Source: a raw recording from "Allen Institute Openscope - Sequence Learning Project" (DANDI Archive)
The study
Head-fixed mice on a running wheel passively watch three 2 s natural movie clips (A, B, C) while two-photon imaging covers four visual cortical areas at two depths each. Random-order sessions come before and after training sessions in which A-B-C repeats for 50 min, followed by 20 min of random order.

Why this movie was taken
It is one of many recordings in the collection, not chosen for its content, so it may be uneventful. It is a training session, sequence repeats 170-180 of 500, with one earlier training session on record. Awake female mouse 688426, 146 days old, Cux2-CreERT2;Camk2a-tTA;Ai93(TITL-GCaMP6f); posteromedial visual cortex (PM), 173 µm deep. GCaMP6f in upper-layer excitatory neurons brightens when a cell fires. Left: fluorescence, fixed contrast. Right: dF/F against each pixel's median in this clip, black 0% to white +53%, extra smoothing; flickering speckle is noise. Pixels 1.2 µm; 142 frames over 59.32 s (about 0.42 s apart), each averaging 4 raw frames, so fast events are blurred. Motion-corrected by the authors. Clips run back to back: A at 0.8 s, B at 2.8 s, C at 4.8 s, then about every 6 s each. Recorded running: near zero until about 24 s, then intermittent bouts (3 s means up to 18 cm/s).

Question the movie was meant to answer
Do cortical neurons come to predict a learned sequence, and is any such prediction common to several areas?

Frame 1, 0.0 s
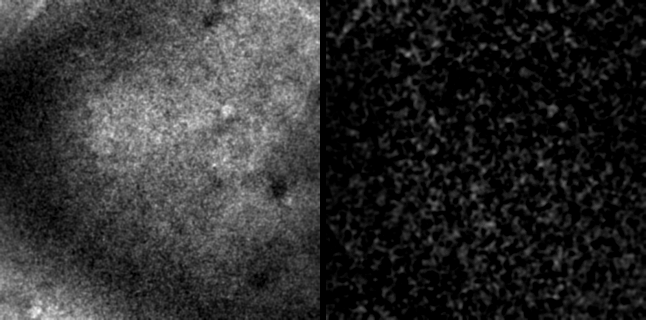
The tissue is upper-layer cortex in PM, a higher visual area that receives input from primary visual cortex as well as from thalamus and other cortical areas. Its excitatory neurons express GCaMP6f: spikes open voltage-gated calcium channels, calcium binds the sensor, and fluorescence rises quickly, then decays over a few hundred milliseconds as the cell clears calcium. Most of the glow here is diffuse, probably neuropil (intermingled dendrites and axons) plus out-of-focus cells, with only a few compact bright spots that could be somata or processes. The broad dark band curving along one side is probably the shadow of a surface vessel, whose blood absorbs light, and the small dark holes are probably vessels running through the plane, so silence in the band cannot be read as neural silence.

The experiment asks whether, after many A-B-C repeats, these neurons come to anticipate the next clip rather than only respond to the current one.

By the clip timing, C is ending and A starts in 0.8 s, while the mouse sits nearly still. The dF/F map shows only scattered speckle, with no convincing cell-sized transient. The population is therefore near its baseline, consistent with sparse upper-layer firing, though weak or single-spike activity could hide in the noise.

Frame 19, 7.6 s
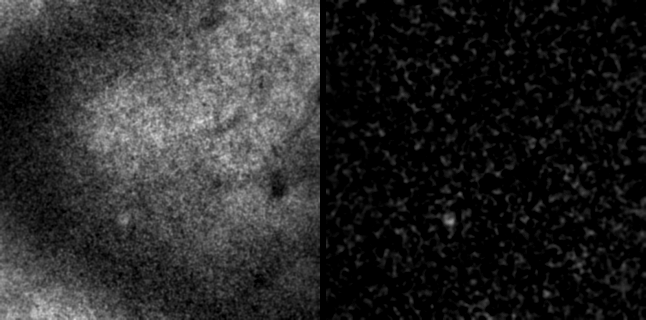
PM opens with a small group of neurons late in C, then single cells take turns over a quiet background, as expected of sparse upper-layer excitatory neurons each probably driven by particular features of the clips. At 0.4 s, 1.6 s into C, four scattered cells fire together, one at the top of the dF/F scale; the weakest sits where a compact spot showed at 0.0 s. By 0.8 s only one of them is still lit, beside the vessel shadow, near saturation just as A begins. It lights again, more weakly, 1.9 s into the next C (6.7 s). Late-C content or anticipation of A would both fit.

A second cell farther along the shadow is lit at 1.3 s, about 0.5 s into A, and saturates 0.4 s into the next A (7.2 s); by now it is fading. That repeat suggests a response to A's opening, but two passes cannot exclude chance, and activity after onset is not evidence of anticipation.

Other neurons light in mid-A (2.1 s), late A (2.5 s) and B, where one reaches the top of the scale at 3.8 s, probably from a burst of spikes, and is dark by 5.0 s. The mouse is almost still, so running is an unlikely cause even of the group.

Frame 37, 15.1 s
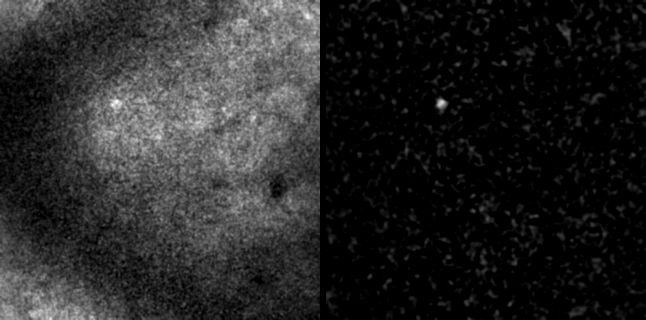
Individual PM neurons begin to repeat at the same points in the clips. The mid-A neuron, faint at 2.1 s, fires strongly at 8.0 s and again at 13.9 s, 1.1-1.3 s into A each time, and the late-A cell of 2.5 s lights again at 8.4-8.8 s. A's content probably drives both, since the mouse remains almost still.

Several cells are active together during B: by 10.1 s, 1.3 s into the clip, one neuron is strongly active, a second is clearly active and a few fainter spots join them, perhaps because that segment contains features several cells share. These have gone by 10.9 s, when a small source beyond the vessel shadow begins to fire at the B-to-C switch; it is brightest at 11.4 s.

The late-C group seen at 0.4 s does not reassemble. The field is nearly silent at 12.6 s, just before A, so this pass shows no sign of population-wide anticipation. The A-opening cell is also dark 0.2 and 0.7 s into the third A, so its response is unreliable rather than merely missed. A further cell follows the mid-A neuron at 14.3 s, and another is bright 0.3 s into B (15.1 s), which could be B's onset response or calcium left from late A.

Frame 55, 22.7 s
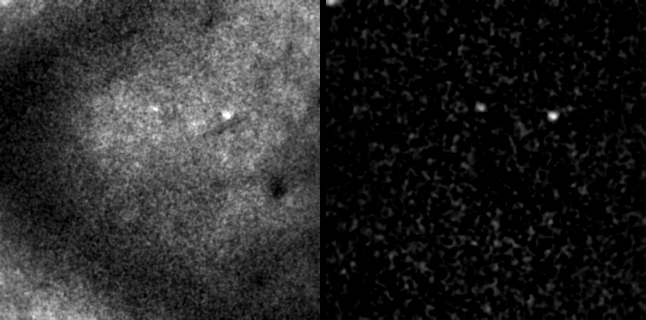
PM's B-responsive neurons keep a schedule while the mouse stays nearly motionless. The cell that fired 1.0 s into B at 3.8 s fires 0.8 s into B at 15.6 s and 0.7 s into the next B at 21.5 s. A second, which fired 1.3 s into B at 10.1 s, is lit 1.6 s into B at 16.4 s, peaks 1.5 s into the next (22.3 s) and is dimming by 22.7 s. Matching phases on three passes each make B's content the likely driver. Mouse primary visual cortex behaves similarly, with sparse firing episodes fixed in time within a natural movie but variable in gain over weeks (PMC8397750).

Between these events, a ring-shaped cell fires during C (17.7 s). Its dim centre fits a soma with sensor in the cytoplasm and little in the nucleus. A fainter ring-shaped neighbour is lit 0.1 s after A starts (18.9 s), early enough that its calcium may have entered late in C. Two separated cells share activity in mid-A (20.2 s); one of them fired at a similar point one pass earlier (14.3 s). Late C is again almost silent.

At 22.7 s another neuron is stronger than the fading one; it was weakly lit at the same point in B at 10.5 s. Late-B content or anticipation of C would fit it.

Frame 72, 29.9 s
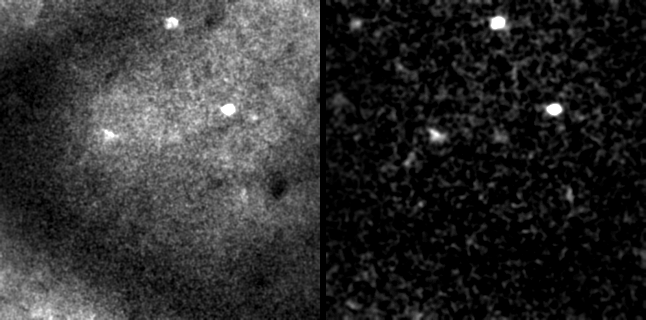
PM thins out through C, then involves more cells as running begins, many of them at their established points in the clips. One neuron fires strongly 0.8 s into C (23.6 s). At 24.4 s three weak sources light together 1.6 s into C, two clearly at sites of the group seen at 0.4 s, so the late-C response is present but faint while the mouse is barely moving. The late-A cell then saturates at 26.5 s, others join around the A-to-B switch, and the early-B neuron saturates 1.0 s into the clip (27.8 s).

Two near neighbours fire strongly together at the end of B (28.6 s). One is the late-B neuron of 22.7 s, now lit 1.7-1.9 s into B on three passes; the mid-B cell is silent this time.

Now, 1.1 s into C, two neurons saturate and an elongated source is also active. One is the ring-shaped C cell of 17.7 s. The other is the central cell of 0.4 s; it lies just beside the late-B neuron, with a repeatable offset, so it is probably a separate cell. Running may be raising the gain, but in PM a large survey found activity falling with running more often than rising, with cells of both signs (PMC8967903).

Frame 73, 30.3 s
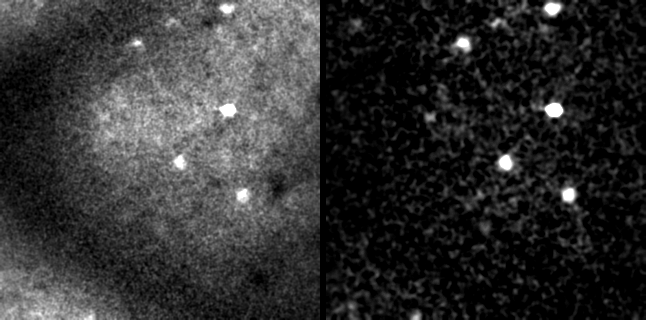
PM's C response turns over within a single sample, now 1.5 s into the clip, and part of a known late-C set reassembles. The central neuron stays saturated, so it has probably kept spiking. The ring-shaped C cell has fallen to a dim remnant and the elongated source is gone, fast but plausible for GCaMP6f if their firing stopped early in the previous sample. Three compact cells, dark one sample earlier, become strongly active, and a fourth brightens sharply beside a small vessel where only a faint signal stood before. A weaker source also appears at the field's edge.

Two of the newly active cells, with the central neuron, lie where the weak trio lit at the same point one pass earlier (24.4 s), and one of them was saturated at 0.4 s. These cells therefore probably prefer this part of C, with larger responses now that the mouse has begun to run; other members are new. They are scattered, so they need not be neighbours to share a drive. Slight axial motion could exaggerate the swap, although active cells keep their positions from pass to pass and the tissue shows no measurable lateral shift.

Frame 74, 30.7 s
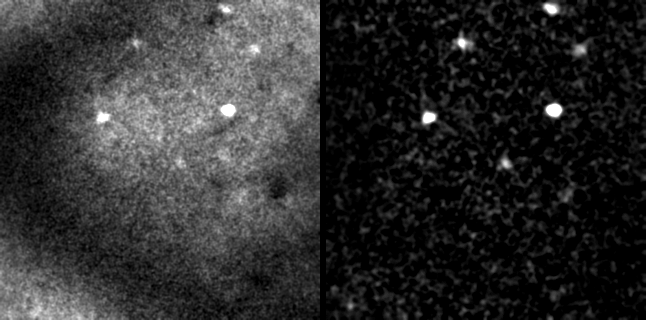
PM passes firing to a familiar late-C neuron in the last moments of the clip. The cell beside the vessel shadow, only faint at 30.3 s, now saturates the dF/F scale; it is the one that lit around the end of C at 0.4-0.8 s and 6.7 s, so it has now done so on three passes. A weaker source appears in a previously quiet spot. The central neuron stays saturated without moving, suggesting continued spiking, and another remains bright near the field's edge. Two scattered cells fade: one is dim and the other almost gone 0.4 s after strong activity, fast enough to be GCaMP6f decay once spiking stops. A third dims less, perhaps because it stopped later. These different time courses fit cells driven separately by the changing scene better than a single field-wide pulse.

The newly strong cell is timed as an anticipatory cell might be, but late-C content is the better reading. In the same mouse five days earlier, before any sequence training, a cell at the matching position fired late in C on five of six random-order presentations, four of them followed by grey. The two planes differ by 12 µm in depth, so the match is probable rather than certain.

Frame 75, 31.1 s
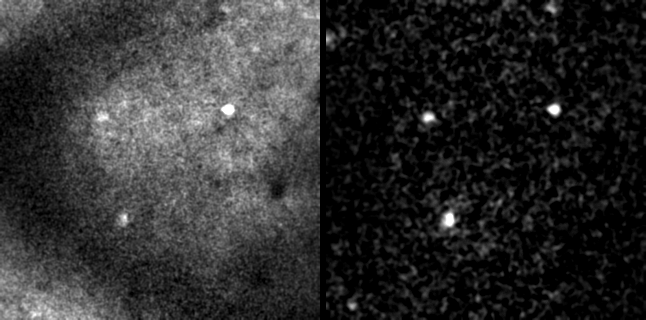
As A replaces C, most of PM's active group shuts down and the A-opening neuron takes over. About 0.3 s into A, the cell farther along the vessel shadow, dark at 30.7 s, reaches the top of the dF/F scale. It fired at 1.3 s and 7.2 s, 0.4-0.5 s into A, so A's opening probably drives it, though it failed on the three intervening passes. Its burst after onset is a response, not anticipation. A smaller source at the field's edge, lit early in A one pass before, is weakly active again.

The cell that saturated late in C now dims but stays in place, as expected if its spiking stopped or slowed near the switch while calcium is still clearing. The central neuron is also contracting to a smaller saturated core, so it is probably past its peak. Three other sources have vanished and the one near the field's upper edge is almost gone, while a faint source beyond the vessel shadow brightens modestly.

The handover is selective: each cell stops or starts on its own schedule, so running, if it contributes, is not lifting all cells equally.

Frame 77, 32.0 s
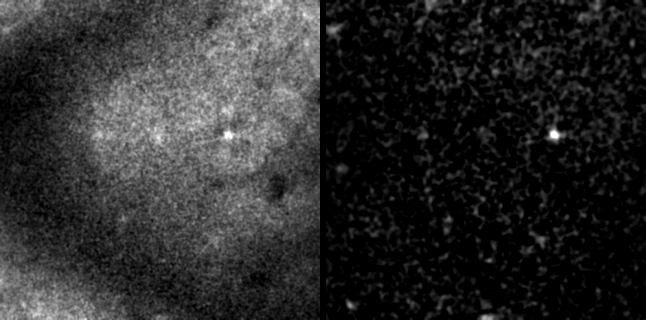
By mid-A, PM's group active across the C-to-A switch has gone quiet and the mid-A neuron is firing strongly on schedule. It lights 1.2 s into A, as it did at 8.0 and 13.9 s and faintly at 2.1 s, after missing two passes, so a scene at that point in A probably drives it. It was dark at 31.6 s and sits near the fading central late-C cell, but at its own repeatable position, so the two are separate neurons.

All three cells bright at 31.1 s fall to faint traces 0.8 s into A and are nearly gone by 1.2 s. They probably stopped spiking around or soon after the switch, leaving the sensor to release calcium as the cells cleared it. The A-opening cell therefore gave only a brief response, and the late-C cells did not fire on into A.

The shared drop could partly reflect slight axial motion, although a modest source beyond the vessel shadow persists throughout. Nothing here tests anticipation of B, still 0.8 s away.

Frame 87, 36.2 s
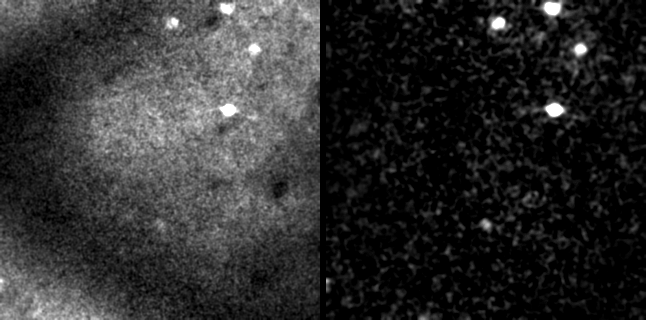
PM runs through A, B and C with known cells at their usual points, and by 1.4 s into C many of the late-C neurons are active together again. At the A-to-B switch (32.4-32.8 s) a source beyond the vessel shadow becomes strong while the late-A cell fades; both were active there one pass earlier. Late-A scenes or anticipation of B could drive them. The early-B neuron saturates 0.4-0.9 s into B, as on most passes, and is dimmer by 1.3 s, consistent with calcium clearing after its firing slowed.

A neuron is clearly lit 0.1 s after C begins (34.9 s) and gone by 35.3 s. It was also lit 0.2 s into C at 29.0 s, too early for C to be a likely driver, so late-B content or anticipation of C would fit.

Four cells not lit at 35.3 s now reach high dF/F, and a fifth glows weakly. The central, edge and ring-shaped cells are the same ones that were strong at 29.9-30.3 s, the fourth was weakly lit at 30.7 s, and the fifth belonged to the group at 0.4 s. Repeated identity and timing make C's content the probable selector. Other cells strong at 30.3 s are missing, so participation varies.

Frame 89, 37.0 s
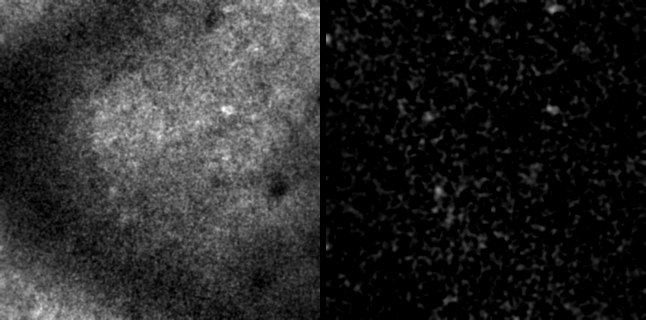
PM's late-C response collapses around the switch to A, with nearly the whole active group falling silent together. The shutdown begins in stages: 1.8 s into C (36.6 s), the ring-shaped cell and the weak source have already faded, while the other three persist. The late-C cell beside the vessel shadow now fires strongly, at the same point as on the previous pass (30.7 s) and near the end of C at 0.4-0.8 s and 6.7 s. By 37.0 s, about 0.2 s into A, it and the central and edge cells are faint remnants in place, and the fourth is gone.

They probably stopped spiking late in C, as the scene driving them ended, leaving the sensor to lose calcium. A fall this steep and shared could include slight axial motion.

The order of recruitment is therefore conserved: the ring-shaped cell leads and the shadow-side cell comes last, as expected if successive scenes in C drive different neurons. The last cell's timing would suit anticipation of A, but late-C content explains it better. No strong A-opening response has appeared, unlike at 31.1 s, although visual delay and sensor rise time make 0.2 s an early test.

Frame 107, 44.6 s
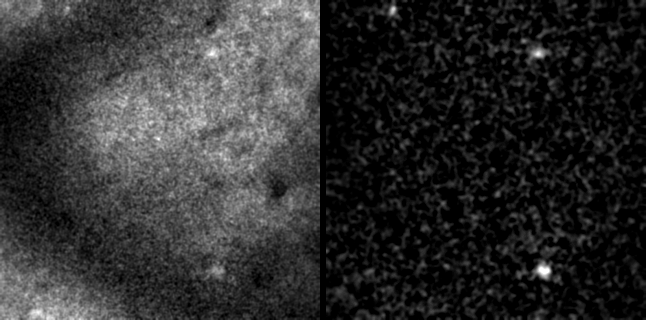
PM goes through a subdued pass in which familiar cells still respond, then the late-C group returns although the mouse has stopped running. The mid-A neuron fires 1.1 s into A (37.9 s) and the mid-B neuron 1.2 s into B (40.0 s), while the early-B neuron fails. Little stands out as C arrives.

At 42.1 s, 1.3 s into C, the ring-like central soma and the edge cell are clearly active with one weaker companion. By 42.5 s five late-C cells are lit together, including the one beside the vessel shadow. All were active at about this point on earlier passes. Responses are weaker than at 30 or 36 s, but their return with recorded running near zero shows that C recruits them without it.

The shadow-side cell lingers at the switch, then the A-opening cell lights 0.4 s into A (43.3 s). By now two scattered late-A cells fire strongly and a smaller source glows beyond the shadow. All three were active at this point at 32.4-32.8 s, and one also in several earlier passes, so late-A scenes are a likely driver. A cell at that one's position in the same mouse, before any training, fired late in A before B, C and grey alike.

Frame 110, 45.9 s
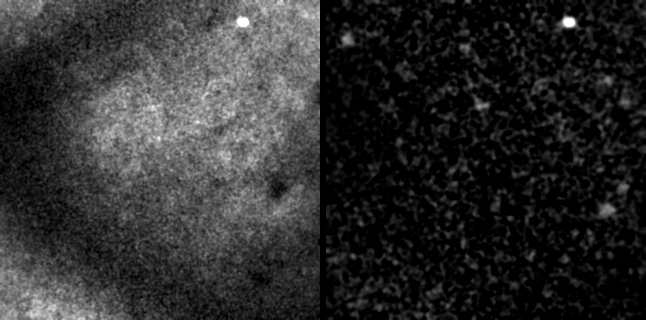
As B replaces A, PM's late-A cells shut down and the early-B neuron takes over once more. One of the two strong late-A cells is gone and the other is a faint remnant 0.2 s into B (45.0 s), so both probably stopped spiking around the switch. The source beyond the vessel shadow instead strengthens at 45.0 s and has almost gone by 45.4 s; it crossed the switch in the same way at 26.5-26.9 s and 32.4-32.8 s. That timing could reflect the end of A, anticipation of B or an early response to B, and a fixed order cannot separate them.

The early-B neuron is dark at 45.0 s, modestly active 0.6 s into B, and saturates the dF/F scale at 1.1 s. It is the same cell that fired at this point on most earlier B passes, including 33.2-33.7 s, so B's content probably recruits it and calcium builds as it keeps spiking; its timing is too late to count as anticipating B.

A few weak sources also appear, one beside a vessel and one beyond the shadow. Both positions were weakly lit in B at 27.8 and around 33.5 s, which favours weakly firing B cells over axial motion.

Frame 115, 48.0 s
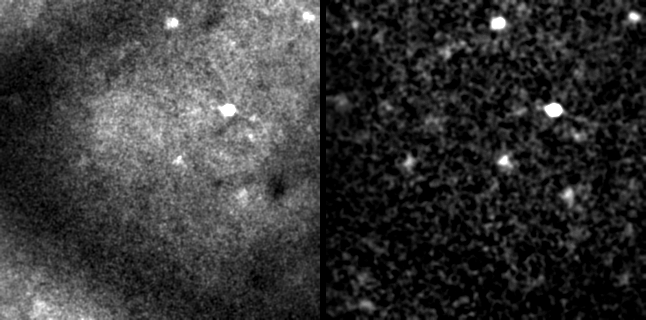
PM moves from late-B cells into another strong C response, again through repeating neurons. The early-B neuron dims and is dark by 46.7 s, so its spiking probably stopped soon after 45.9 s. Three nearby sources then light just before C. Two are the late-B pair of 28.6 s and soon fade. The third strengthens 0.2-0.3 s into C before fading; it was also lit at this switch at 29.0 and 34.9 s. Anticipation of C would suit it, but a cell at its position in the same mouse five days earlier, before any training, fired around the end of B on seven of eight random-order presentations, whether C, A, B or grey followed. Late B, or B's ending, is the likelier driver.

At 47.5 s other cells take over. The ring-shaped C cell, modest then, saturates by 48.0 s as its calcium builds, and the central neuron saturates abruptly. The cell that joined at 30.3 s beside it in the group also returns, with an edge source and several weaker cells. Running is brisk, and the response is larger than at 42 s, when the mouse was nearly still, so content seems to select the cells while running may add to their number or gain. The diffuse dF/F also rises, suggesting neuropil activity or slight axial motion.

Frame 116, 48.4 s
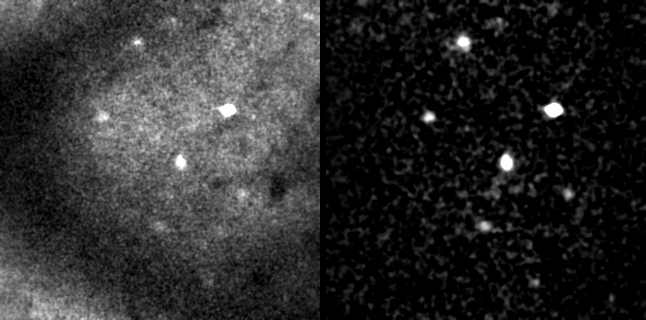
PM's C response changes membership in a repeatable order: by 1.6 s into the clip, firing has passed from early to late C cells, probably as the scene changes. The ring-shaped C cell and one at the field's edge fall to faint traces, and a weak source disappears. They probably stopped spiking soon after the last sample. Two cells become strongly active, one of them the late-C neuron beside the vessel shadow, along with two weaker sources. The central neuron stays saturated in place, so it has probably kept spiking, while another active cell remains saturated and broadens as its calcium builds.

The turnover repeats that at 29.9-30.3 s with the same neurons: the ring-shaped cell hands over, the central cell persists, and three others active now were strong at 30.3 s. The edge cell that was strong at 30.3, 36.2 and 42.1 s is missing, so membership varies between passes. Image content is the probable driver of this order. Diffuse dF/F falls back at the same time, and axial motion may exaggerate the swap. With A 0.4 s away, late-C tuning explains the newly active cells better than anticipation, since they hold a fixed place in C's sequence.

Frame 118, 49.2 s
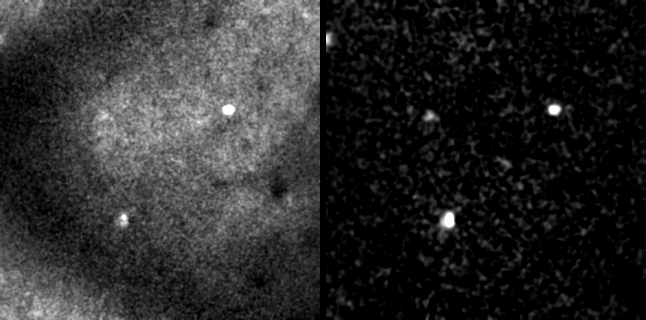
PM hands activity from late-C cells to its A-opening cells, each on its own time course. At the switch (48.8 s), two late-C cells are already dimming and the weak sources are gone, so their spiking probably ended late in C. The shadow-side late-C cell instead climbs to saturation, then is faint 0.4 s later. It peaked at the same point at 30.7 and 36.6 s, too early for A to be a likely driver, so late-C tuning is the simplest reading. The central neuron stays saturated in place but its core shrinks, consistent with slowing spikes and calcium clearing.

By 0.3 s into A, the A-opening neuron farther along the shadow is strong. It is the same cell that fired early in A at 1.3, 7.2, 31.1 and 43.3 s, though not on every pass. The source at the field's edge also recurs, having been lit early in A at 25.2 and 31.1 s. A's opening probably drives both; they start after the switch, so neither is evidence of anticipation.

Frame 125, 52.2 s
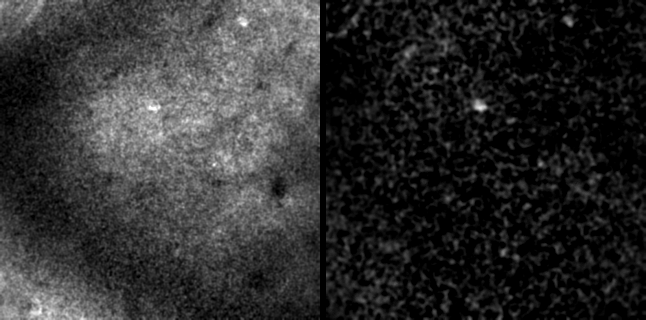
PM winds down to near silence late in A, then the B cells fire in their usual order. The central late-C neuron drops from saturation to a trace 0.7-0.8 s into A. The A-opening cell stays strong to that point and is almost gone by the next sample, as expected if its spiking stopped later; slight axial motion could sharpen the first drop. At 50.1 s a few modest sources light briefly. One, beside the faded central cell, is the mid-A neuron, and another, toward the edge, is the cell that fired 1.3-1.5 s into A at 14.3, 20.2 and 26.1 s.

By 50.5 s, 0.4 s before B, only faint signals remain. The late-A cell that saturated at 44.6 s is silent and its companion is barely visible, so these late-A responses vary from pass to pass and could not supply a reliable forecast of B.

The early-B neuron lights 0.4-0.5 s into B, strengthens by 0.9 s and dims by 1.3 s. The mid-B neuron of 10.1, 16.4, 22.3 and 40.0 s is now active in its turn. Two cells keeping their order from early to mid-B fit successive scenes driving different neurons.

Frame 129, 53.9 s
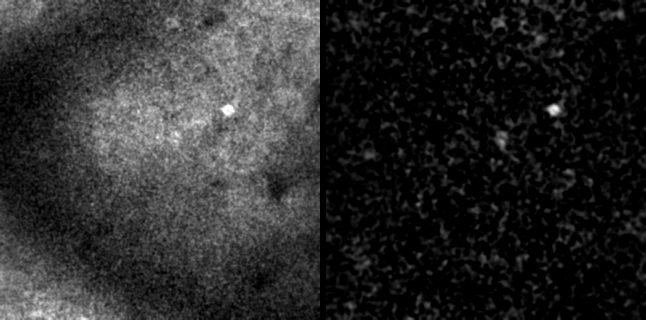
PM goes nearly silent across the B-to-C switch, then C starts to recruit its neurons again at the usual point, with running back near zero. The mid-B neuron fades to background within one sample (52.6 s), so its spiking probably stopped soon after 52.2 s. No strong cell fires in the last 0.3 s of B or the first 0.5 s of C, which gives no sign of population-wide anticipation of C. The late-B pair of 28.6 s and the cell that crossed this switch at 34.9 and 47.1 s are all quiet, so those responses are unreliable from pass to pass.

By 1.0-1.1 s into C, the central late-C neuron, dark one sample earlier, is strongly active, probably from an abrupt burst. A second source, barely above the speckle at 53.4 s, is now modestly lit, as if firing more weakly. The ring-shaped C cell, saturated at this point at 29.9, 35.8 and 48.0 s, barely responds. So far, C is selecting a known cell, but the group is smaller than at 48.0 s, perhaps because the mouse is no longer running.

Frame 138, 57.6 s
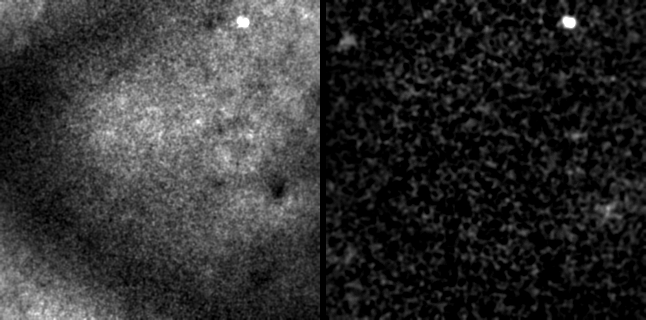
PM's late-C group assembles fully while the mouse is still, shuts down around the switch to A, and leaves A almost silent before B drives its usual neuron. At 54.3 s, 1.4 s into C, the central and edge cells saturate or nearly so, two others are strong and a fifth is weakly lit, all at positions active in earlier C passes. Recorded running is near zero, so C's content can recruit a strong group without it. By 1.8-1.9 s (54.7 s) the central cell is still bright, two companions are dimming, and the shadow-side late-C cell is modestly lit at its usual late point. All have gone 0.2-0.3 s into A. They probably stopped spiking late in C, though so steep a shared fall could include slight axial motion.

Neither the A-opening cell (55.1 and 55.5 s) nor the mid-A neuron fires on this pass, so their responses are unreliable. Late A is quiet too (56.4 s), giving no sign of B being anticipated.

The early-B neuron, only faint 0.3-0.4 s into B, saturates at 0.7-0.8 s, as spiking driven by B's content would produce. Diffuse dF/F rises with it, suggesting neuropil activity or axial motion, and two weak sources reappear at B positions used earlier.

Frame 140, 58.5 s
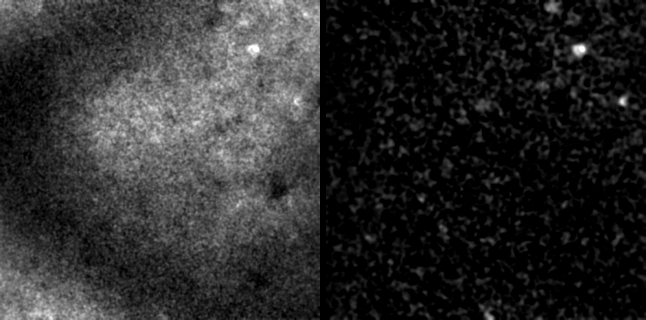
Late in B, PM hands activity from the early-B neuron to a small, different set. The early-B cell stays saturated in place 1.2-1.3 s into the clip (58.1 s), so it probably kept spiking, and the mid-B neuron is weakly lit at its usual point. By 58.5 s the early-B cell has vanished, a steep fall even if its spiking stopped soon after 58.1 s. A nearby cell is now strongly active and another farther away is bright; both were dark one sample earlier. Neither is new. The first belongs to the late-C group, active at 36.2 and 54.3 s, and was also lit late in B at 34.5 s, so it probably responds to features found in both clips. The second fired late in B at 28.2 s. Fainter sources also appear at the field's edges.

With C about 0.3 s away, these cells could be anticipating it, but late-B scenes explain them more simply, and the last switch into C was nearly silent. Diffuse dF/F falls and the background texture changes, so slight axial motion may exaggerate the swap.

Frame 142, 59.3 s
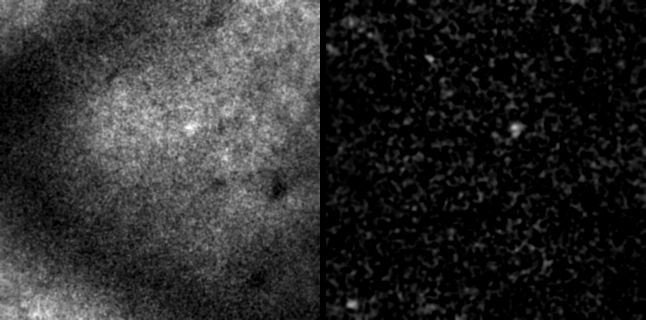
PM passes activity across the B-to-C switch through cells that have marked it before, then quiets early in C. Both strong late-B cells are gone by 58.9 s, so their spiking probably ended before C began, although a fall this steep could include slight axial motion. In their place a central neuron, dark one sample earlier, saturates the dF/F scale, with one of the late-B pair weakly active and a dim source farther off. This sample falls within 0.1 s of C's start, so visual delay and sensor rise time make C an unlikely driver.

The central neuron was lit at this switch at 29.0, 34.9 and 47.1 s, but not at 53.0 s. Because a cell at its position fired around the end of B before training, whatever came next, a response to late B or its ending fits better than learned anticipation of C.

By 59.3 s, 0.4-0.5 s into C, the central neuron has dimmed in place, as expected if its firing slowed and calcium is clearing, and its two companions have faded. A modest source appears beyond the vessel shadow, where activity has not followed the clips consistently. The recording ends before C's usual recruitment point, so that pattern gets no further test.

